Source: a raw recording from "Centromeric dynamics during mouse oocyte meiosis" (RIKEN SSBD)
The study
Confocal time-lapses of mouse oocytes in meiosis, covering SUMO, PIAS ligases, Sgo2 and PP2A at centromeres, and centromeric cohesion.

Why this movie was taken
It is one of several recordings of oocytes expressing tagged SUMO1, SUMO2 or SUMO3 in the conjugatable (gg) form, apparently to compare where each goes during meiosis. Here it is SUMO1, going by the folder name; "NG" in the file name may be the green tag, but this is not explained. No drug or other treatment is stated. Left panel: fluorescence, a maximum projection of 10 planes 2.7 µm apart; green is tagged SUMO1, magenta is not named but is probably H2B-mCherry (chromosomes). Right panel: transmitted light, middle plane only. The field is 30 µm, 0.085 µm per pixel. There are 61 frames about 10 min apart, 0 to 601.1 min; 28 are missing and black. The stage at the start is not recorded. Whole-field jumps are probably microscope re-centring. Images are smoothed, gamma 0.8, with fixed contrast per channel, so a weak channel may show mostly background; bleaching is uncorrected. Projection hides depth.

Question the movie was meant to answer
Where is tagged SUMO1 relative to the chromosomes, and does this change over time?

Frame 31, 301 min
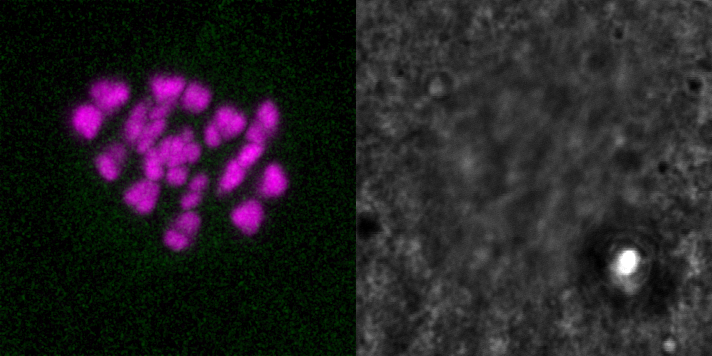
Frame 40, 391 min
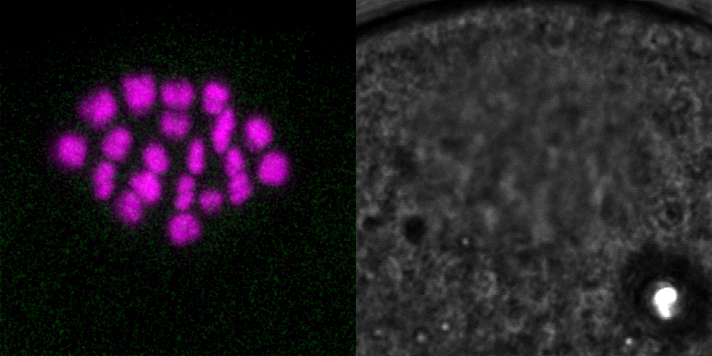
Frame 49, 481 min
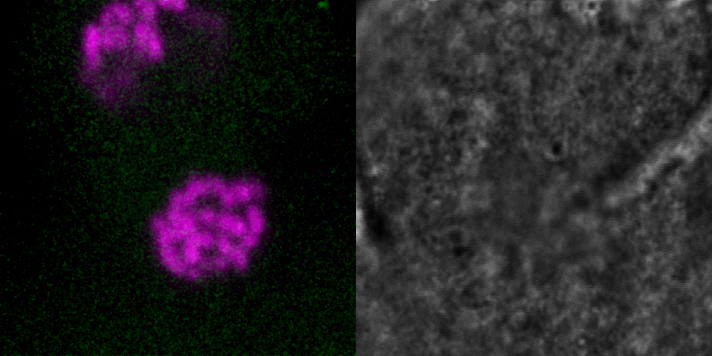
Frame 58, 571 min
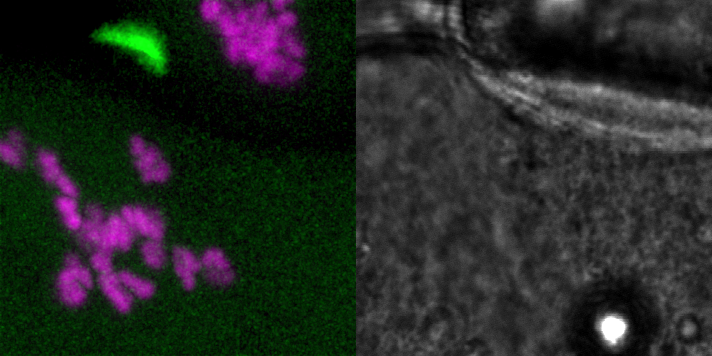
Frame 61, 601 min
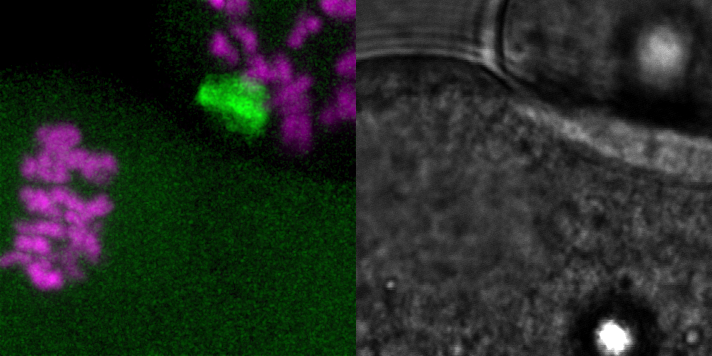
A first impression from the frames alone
Diffuse SUMO1 coats the compact chromosomes briefly between the two meiotic divisions. Seen (recorded in the notes): no chromosomal SUMO1 stands out on the set in view at 481 min, the chromosome bar carries about twice the neighbouring SUMO1 at 501 min, and this is nearly gone once chromosomes scatter by 571 min. The coat follows chromatin instead of forming foci. Known: CDK1 activity falls at anaphase I and rises again for meiosis II. Inference: sumoylation of chromatin proteins may be permitted only in this low-CDK1 window, perhaps during compaction. Missing frames and the change in depth limit the timing.

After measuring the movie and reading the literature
SUMO1 briefly coats egg chromosomes between meiotic divisions
In a mouse egg, a tagged form of the small protein SUMO1 gathered over the clumped chromosomes just after the first meiotic division and had largely gone once they spread out again, a rise and fall seen clearly in two eggs and faintly in a third.

No movie here tests whether this SUMO1 is conjugated, or what controls it: there is no non-conjugatable control and no CDK1 measurement. What can be tested is whether the coat exists and comes and goes.

It exists. A mouse oocyte does not rebuild a nucleus after anaphase I; its chromosomes clump, then spread for meiosis II (established knowledge). In the main movie the compact bar at 501 min has 1.95 times the surrounding green; the sets at 481 and 571 min have little. This is a single frame between missing ones, and the bar is cut by the edge.

Projection or compaction could brighten a clumped object, H2B is partly saturated, and 10-minute gaps hide the course. I therefore compared unsaturated pixels of equal H2B brightness: excess 1.3, 12.6 and 2.4 at frames 49, 51 and 58. Green follows H2B at 501 min but not at metaphase or at 571 min, which is against bleed-through. Projection may change the size of the effect but is unlikely to be its source.

Among SUMO1 oocytes with usable telophase frames, 3 of 3 show rise and fall, but only 2 of 3 clear the shifted-mask test. L3 goes 2.5, 6.6, 4.3, 1.5 and 0.3, dim and patchy against a clipped background. L6 is faint (5.3 then 0.1) and no higher than uneven cytoplasm elsewhere in the frame. L2 ends too early, and it and L3 already have modest excess before division, so the coat is an increase, not an appearance from nothing.

It is not special to SUMO1. SUMO2 L11 shows the best course: weak in anaphase, strong within 20 min, fading over an hour. SUMO3 L21 rises too but keeps about half of its excess at the last frame. A bright SUMO1 crescent near the division site may correspond to the midzone SUMO-1 known from mitosis (inference).

I infer, at about 60%, conjugation of SUMO1 to chromatin proteins at late anaphase/telophase I. Trapped free SUMO is the main rival, about 25%. The low-CDK1 gate fits the timing and is otherwise untested.

The nearest paper that I opened reports SUMO-2/3 coating whole chromosomes in mitotic anaphase and telophase (PMC3474960). New relative to it are SUMO1, meiosis and the loss before meiosis II. The probable source, Ding et al. 2018, is titled for a post-anaphase SUMO pathway; file names link these movies to its Figure 1E, but I could not read it. The result is sound in outline, its mechanism open, and its novelty low.

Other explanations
(a) H2B bleed-through: needs green to follow H2B at all stages. Tested; it does not, and at matched H2B the excess still changes about tenfold in the main movie. About 3%. (b) Compaction or maximum projection alone: tested by matched H2B and by later compact sets (L6 frame 55, L3 frame 57) that lack it. The test is imperfect: projection does not conserve totals and H2B saturates. About 7% as the main cause. (c) Free tagged SUMO or tag trapped around clumped chromatin: the needed test, a non-conjugatable or tag-only control, is not in the dataset; about 25%. (d) Focus or re-centring: would change overall brightness, not a local excess of chromosome shape, but it can alter its size, and L3's background fell to black while the coat was seen; about 3% as the main cause. (e) Overexpression forcing abnormal SUMO1 use: endogenous SUMO1 not seen here; not excluded, overlaps with the main reading.

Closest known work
Nearest opened: PMC3474960 (review): in mitosis SUMO-2/3 'eventually coat the entire chromosomes during anaphase and telophase', citing Zhang 2008, whereas SUMO-1 goes to the spindle midzone. Same: whole-chromosome coat at the same stage. Differs: mitosis, and SUMO-2/3, not SUMO1. What is left as new relative to it: a SUMO1 coat, in meiosis, with loss before meiosis II. Ding et al. 2018 (not opened; no open copy found): same oocytes and stage by title; PMC12436617 (opened) says the SUMO pathway and PIAS are needed for pericentromeric cohesion after anaphase I, targets unknown. PMC8445599 (opened): RepoMan transiently SUMO-2 modified in HeLa late telophase; mitotic, one substrate. PMC11496499 (opened): SUMO-2/3 on mouse oocyte chromatin in meiosis I, fixed; no SUMO1 telophase pulse in the passages read. PMC6679583 (opened): C. elegans SUMO lies between segregating chromosomes in early anaphase and leaves in late anaphase. PMC3322456: not in the open collection.

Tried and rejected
Measurements against the reading: L6 frames 52 and 53 are below the shifted-mask maximum (47.0 vs 51.1; 53.5 vs 59.7), as is L3 frame 56 (3.2 vs 4.7). The shifted-mask test is passed by metaphase sets too (main 35 and 43, L2 56, L3 48), so it alone does not mark telophase. L2 has a raised ratio of 1.43 before division and L3 1.46 at frame 48, so 'absent before' is too strong. Per H2B, L3 rises only 2.2-fold (0.017 to 0.038), and the 13-fold of the main movie is 4-fold if the upper frame-49 set (0.027) is used. L6 frames 56-59 gave excesses of 5.6-11.5; I discount them because its mask for bright bodies removed bright background there (background about 60-80), and without it they are 2.6, -0.1 and 0.6. L3's ratio of 4.75 is inflated by a clipped background (63% zero pixels). 'SUMO1-specific' and 'never patchy' were rejected. My first report's use of L6 frames 52 and 55 as a control compared unequal H2B; the matched values now replace it.

